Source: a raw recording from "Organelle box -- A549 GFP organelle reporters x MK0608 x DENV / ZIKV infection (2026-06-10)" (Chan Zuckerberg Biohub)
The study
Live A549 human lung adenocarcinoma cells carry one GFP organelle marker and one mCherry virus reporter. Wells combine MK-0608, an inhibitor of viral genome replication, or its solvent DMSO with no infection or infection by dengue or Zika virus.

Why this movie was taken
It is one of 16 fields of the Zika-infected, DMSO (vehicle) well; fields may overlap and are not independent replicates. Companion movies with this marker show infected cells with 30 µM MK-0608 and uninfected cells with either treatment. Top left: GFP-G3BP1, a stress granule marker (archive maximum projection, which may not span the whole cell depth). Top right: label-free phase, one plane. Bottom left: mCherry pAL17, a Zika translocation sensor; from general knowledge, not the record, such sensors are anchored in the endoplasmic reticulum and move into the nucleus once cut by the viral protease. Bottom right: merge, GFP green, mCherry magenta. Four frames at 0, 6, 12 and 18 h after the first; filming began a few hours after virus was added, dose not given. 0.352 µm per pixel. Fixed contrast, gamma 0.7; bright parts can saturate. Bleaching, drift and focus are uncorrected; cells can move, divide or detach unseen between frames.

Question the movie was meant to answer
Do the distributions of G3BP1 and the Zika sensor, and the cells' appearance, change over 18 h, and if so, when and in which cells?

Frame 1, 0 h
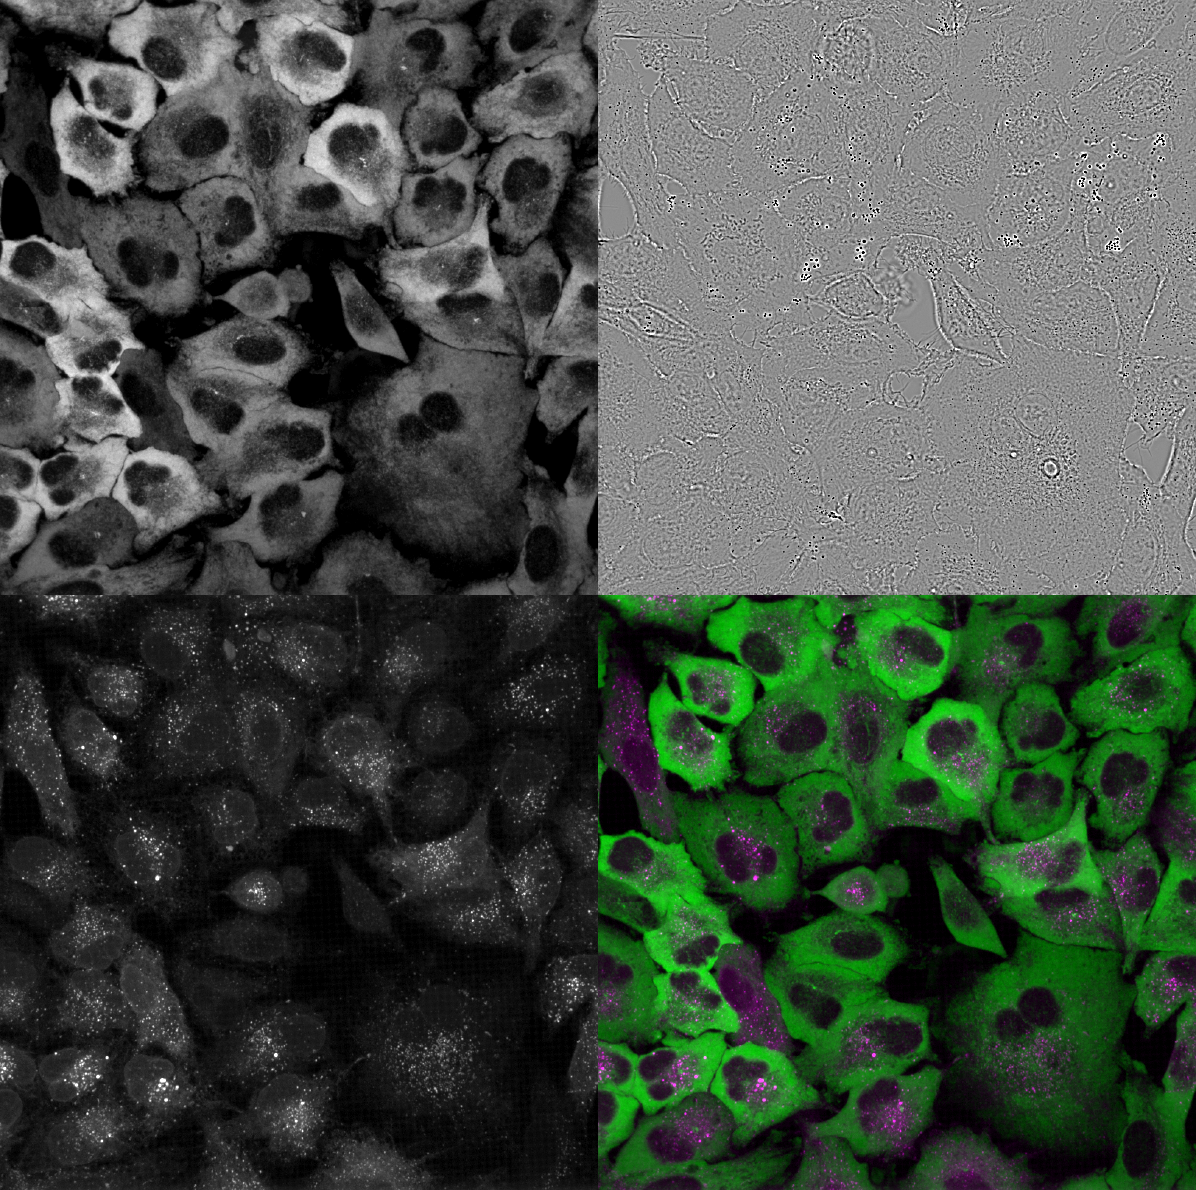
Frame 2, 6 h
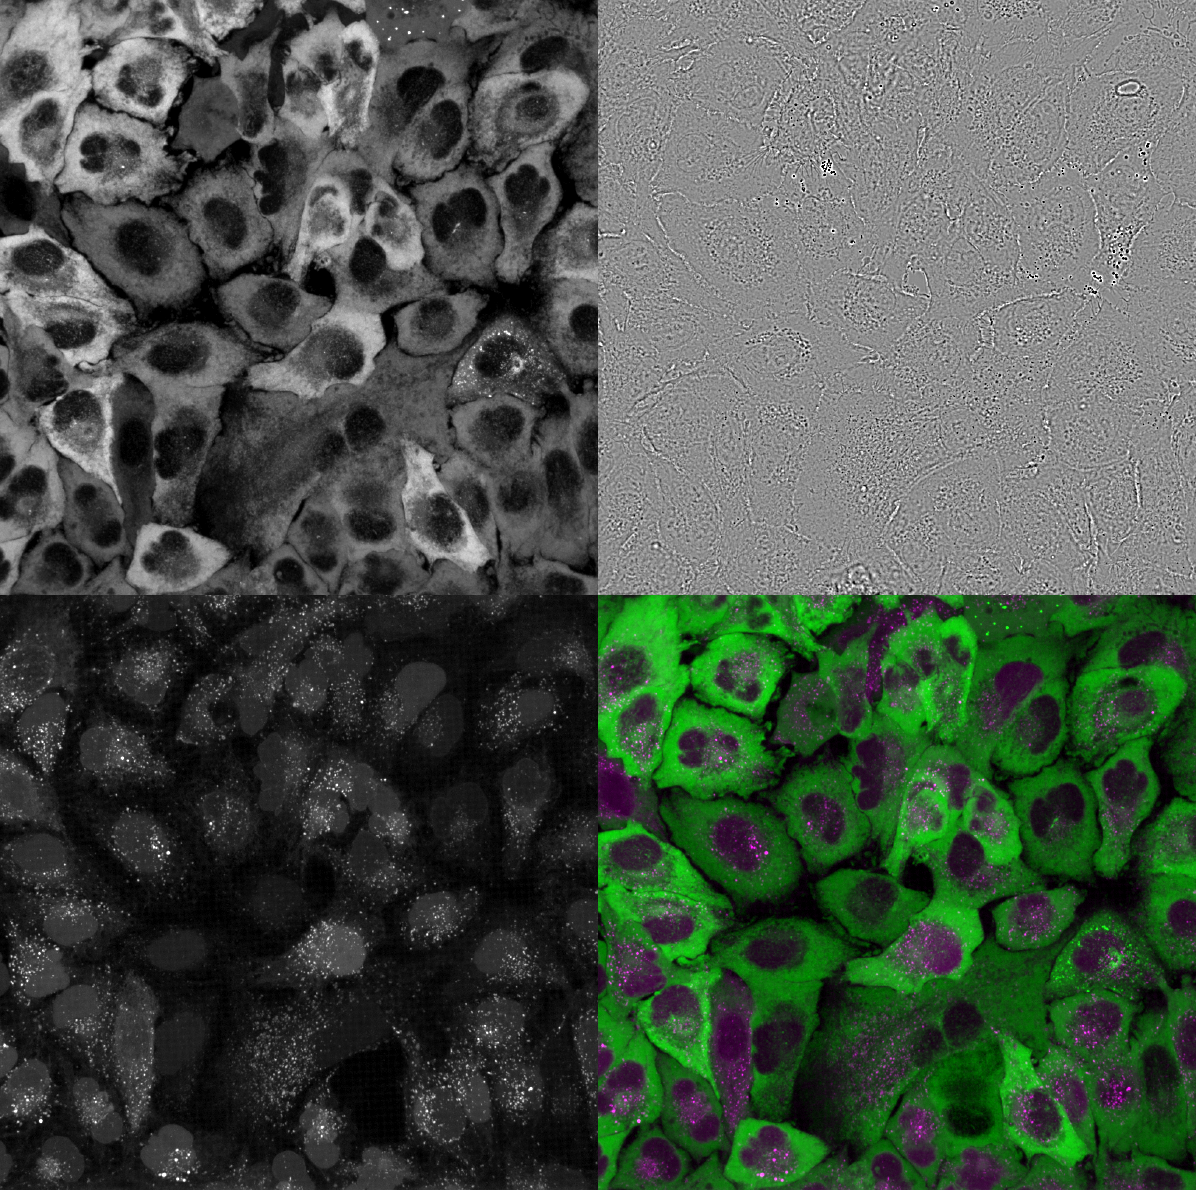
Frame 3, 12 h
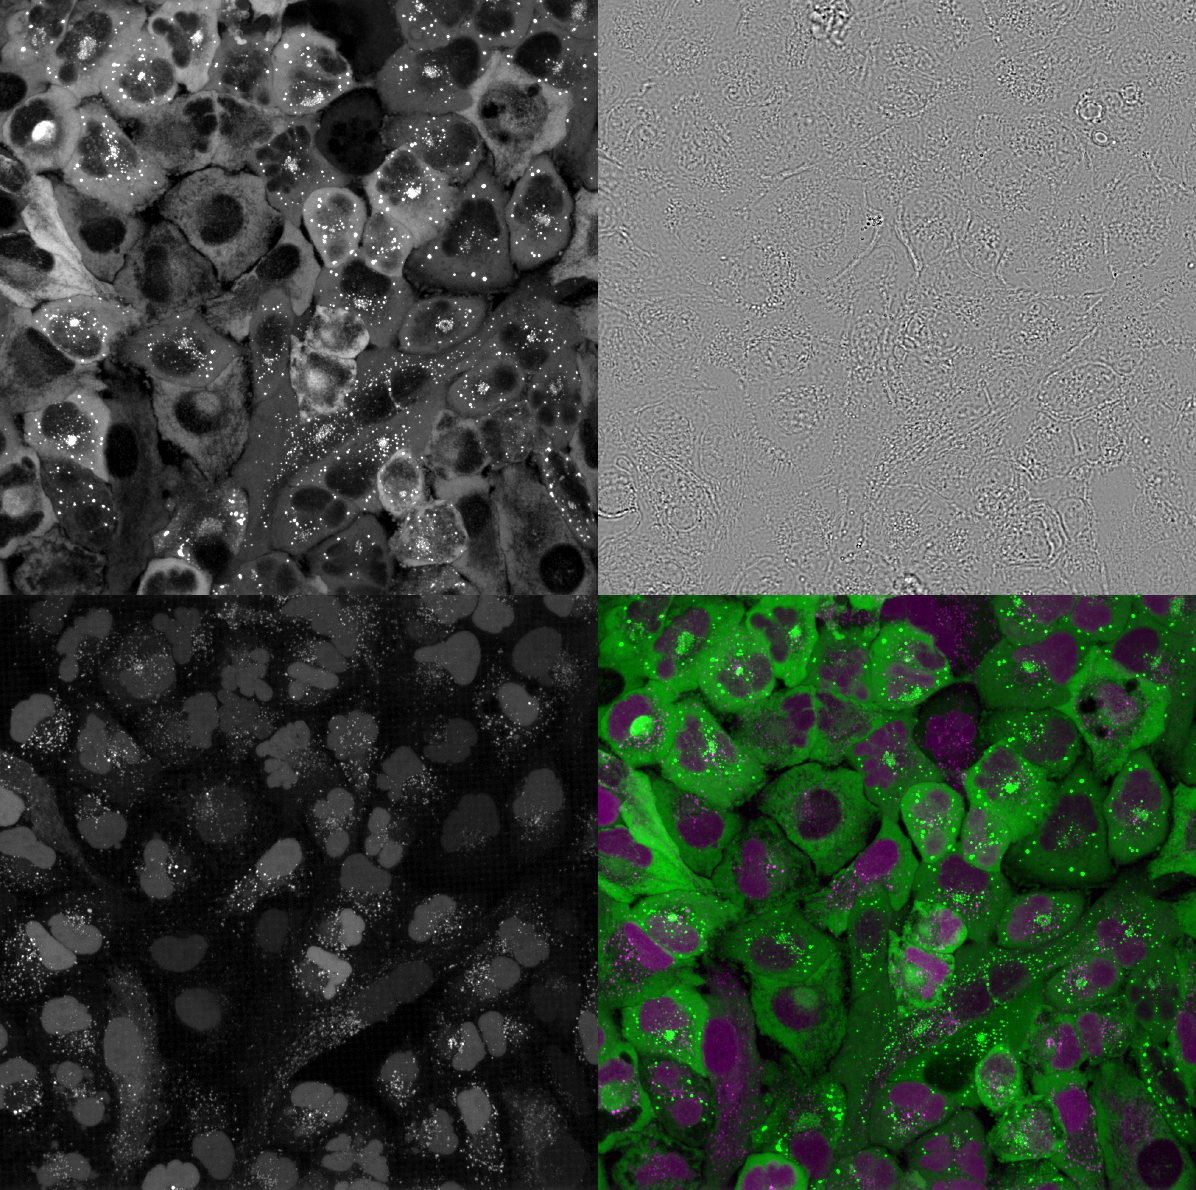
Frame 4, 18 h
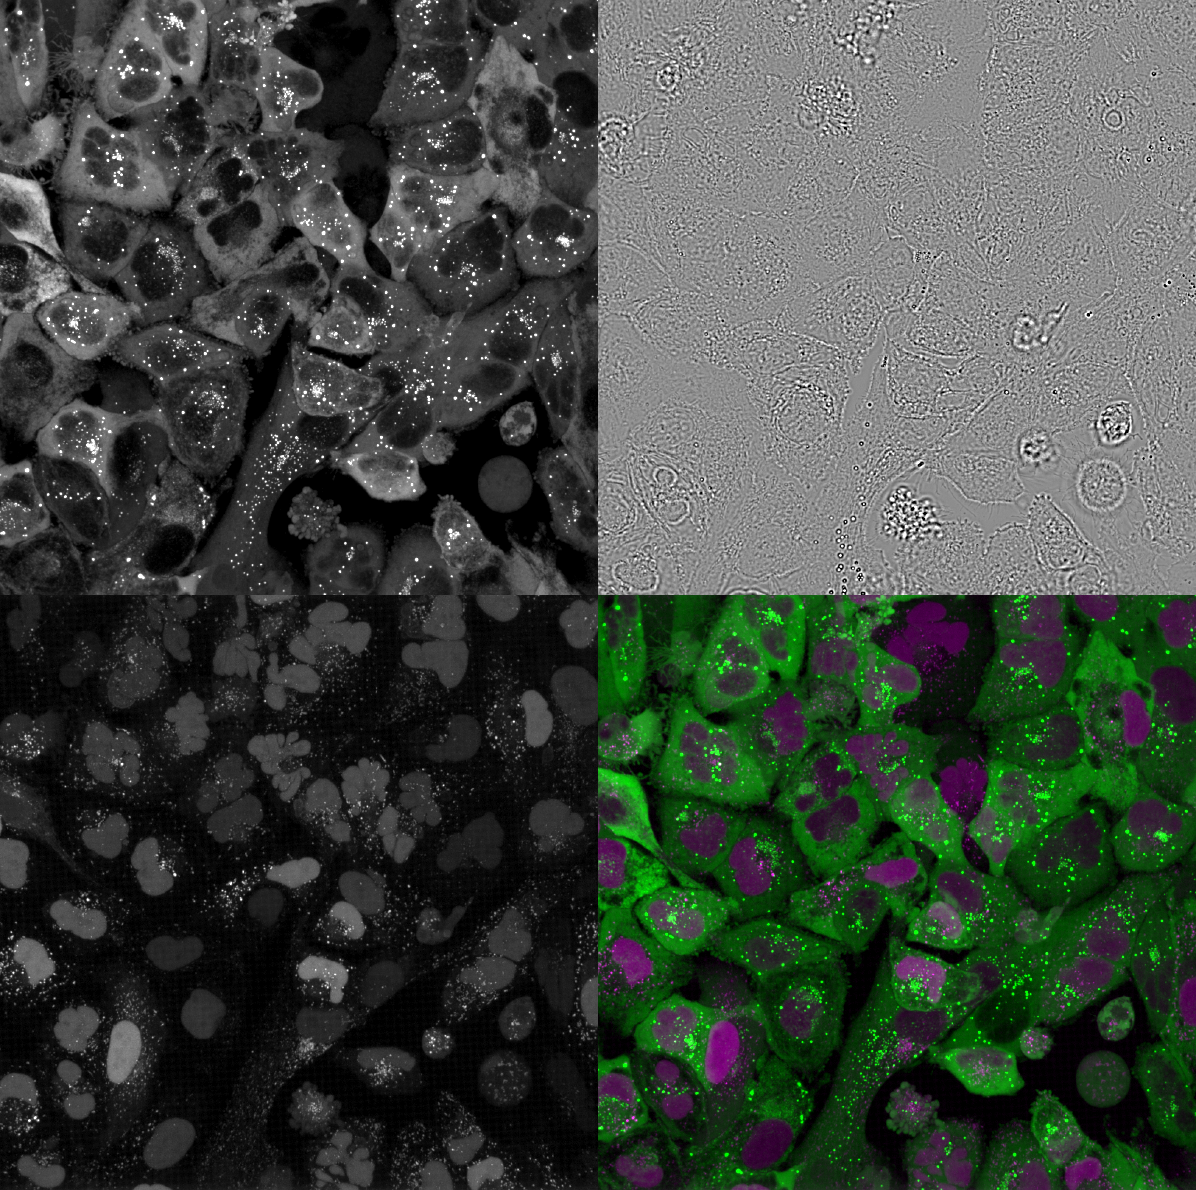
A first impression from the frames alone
Many cells condense G3BP1 in one interval, at least 6 h after most nuclei have filled with sensor, and the pairing within single cells is loose. Seen: most measurable nuclei are sensor-enriched at 6 h while G3BP1 is almost everywhere dispersed. Foci become common only at 12 h, including in the giant cell with weak nuclear sensor and in a cell with no detectable sensor. Some cells with bright nuclei stay dispersed. Known: PKR responds to double-stranded RNA, not to protease, and PKR-dependent eIF2α phosphorylation is reported to be late in Zika-infected A549 cells. Inference: condensation may follow a separate trigger, such as exposure of hidden RNA, interferon priming of PKR, or loss of a viral block on granules, and not cumulative protease output. A trigger shared between cells would explain the common timing.

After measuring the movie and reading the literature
Zika protease sensor rises before stress-granule foci
Across three fields of one Zika-infected well, 25 of 117 measured nuclei had taken up a viral-protease sensor at 6 h when only 7 showed G3BP1 foci, rising to 61 and 46 of 111 at 12 h, but the two signs matched only loosely and their order within single cells was not resolved.

What cannot be decided comes first. The order and lag within single cells, and the trigger for G3BP1 condensation, need dense tracking and PKR, eIF2alpha and dsRNA readouts that these four-frame movies lack. The statement below is about populations in one infected well.

Zika-infected A549 cells show two changes: the protease sensor collects in nuclei, and G3BP1 gathers into cytoplasmic foci. Over three fields, sensor-enriched nuclei number 2/107, 25/117, 61/111 and 60/97 at 0, 6, 12 and 18 h; foci-positive nuclei 1/107, 7/117, 46/111 and 50/97. In the main field foci jump from 2/33 to 17/28 between 6 and 12 h. Only 3 of 366 uninfected nuclei pass as foci-positive, so shared imaging artefacts do not explain the rise.

The first reader's wording is too strong in three places. Most nuclei are not filled at 6 h (13/33 pass), and sensor still rises in 20 of 23 tracked cells. 'At least 6 h' cannot be read from 6-h frames. And 4 of the 7 foci-positive nuclei at 6 h are not sensor-enriched, so sensor-first is not shown for every cell.

Loose pairing stands, but not independence. At 12 h, 30 of 61 enriched nuclei lack foci and 15 of 46 foci-positive nuclei are not enriched. In 23 cells followed by eye, early sensor did not predict later foci (p=0.44), though the sample is small and unblinded. One sister field has a clear association (rho 0.36; odds ratio 25.5 at 18 h), another none. Maximum projection, neighbouring foci and variable reporter expression would all loosen true pairing.

In one MK-0608 field, enriched nuclei reach 20/39 at 18 h, but only 3 of those 20 have foci, against 31/61 in untreated fields at 12 h (p=0.008) or 17/41 in fields of similar sensor level (p=0.046). A looser segmentation gives 9/39 against 61/103: same direction, less extreme. With one drug field and non-independent cells this is suggestive. Delay and lower RNA fit equally.

A later stress response through PKR and eIF2alpha is the best guess, from literature. The nearest paper, PMC10653888, reports in Zika-infected A549 cells late, PKR-dependent, interferon-independent eIF2alpha phosphorylation, with only about 40% of stressed cells envelope-positive: lateness and loose pairing are already anticipated. What is left is the live sensor-with-G3BP1 view. Other papers report few or no granules, including in A549, so the frequency here is a discrepancy that GFP-G3BP1 expression may contribute to. No paper accompanies the record. I rate this a new case of a known kind.

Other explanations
1. One cell-autonomous progression with a fixed lag, blurred by 6-h sampling and variable reporter expression: about 40%, overlaps the best explanation, not rejected; the joint delay in the drug field fits it.
2. Foci follow viral RNA, which MK-0608 lowers relative to protease: about 25%, not separable from delay.
3. Shared synchronising trigger: about 10%. Sister fields rise more gradually, the drug field begins late with foci clustered in one part, and interferon is reported dispensable for eIF2alpha phosphorylation. A paracrine signal within the infected well, for which local clustering could even speak, is not excluded.
4. Loss of a viral block on granules: about 10%, untestable here; Zika is reported to suppress granules.
5. Imaging artefact as the whole cause: under 5%, same processing shows no rise in uninfected fields. Maximum projection can overlay a neighbour's or overlying foci on a cell, miss foci outside the stack, and so inflate apparent looseness of pairing. Gamma was undone but the black point affects ratios; GFP-G3BP1 expression may lower the foci threshold.
6. Dying-cell aggregates: minor; foci occur in flat, spread cells.

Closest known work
NEAREST: PMC10653888 (opened, passages). Same: Zika in A549, late stress (p-eIF2alpha after 12 h, peak 24 h, PKR-dependent), loose pairing (about 40% of p-eIF2alpha-positive cells envelope-positive), and a call for live imaging. Differs: fixed cells, no G3BP1 or protease sensor in passages read. Left as new: the same loose, late relation seen live with a protease sensor and G3BP1, and the drug-field comparison.
PMC9640912 (opened, passages): dengue in U2OS, similar sensor, 20-min frames, entry from about 8 h, half maximum about 14 h, gradual; no granule marker.
PMC6613768 (opened, passages): Huh7, 24 h, 1-25% of unstressed Zika-infected cells with granules; fixed.
PMC5531678 (opened, passages): Vero, 0% of unstressed infected cells with granules; conflicts in extent.
PMC11236161 (opened, passages): states no granule induction by Zika in HeLa and A549; conflicts with this movie.
PMC12472450 (not opened; abstract opening in a check calls conclusions in the field conflicting).

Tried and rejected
First segmentation admitted inter-cell gaps; a check tightened it, keeping the population order and loose pairing but changing the drug-field fraction (9/39 to 3/20). Both segmentations lose lobed and low-GFP nuclei. Within-field association: C6_5 odds ratio 3.9 and 1.3, C6_13 3.5 and 25.5 (the last p=0.0005), C6_8 0.7 and 1.0 at 12 and 18 h: inconsistent rather than absent. Sensor signal fell from 6 to 12 h in 3 of 23 tracked cells, including two foci-positive cells with the highest 6-h values, 0.144 and 0.138, so high early sensor can accompany foci. Bleaching/focus rejected as cause: mean GFP falls 22% in the main field and 11-18% in uninfected fields while foci rise only with virus. Saturation about 0.6% of GFP pixels in late frames does not create foci. HCV granule-oscillation search gave no closer match. A folder in /data that I had not opened was not used.

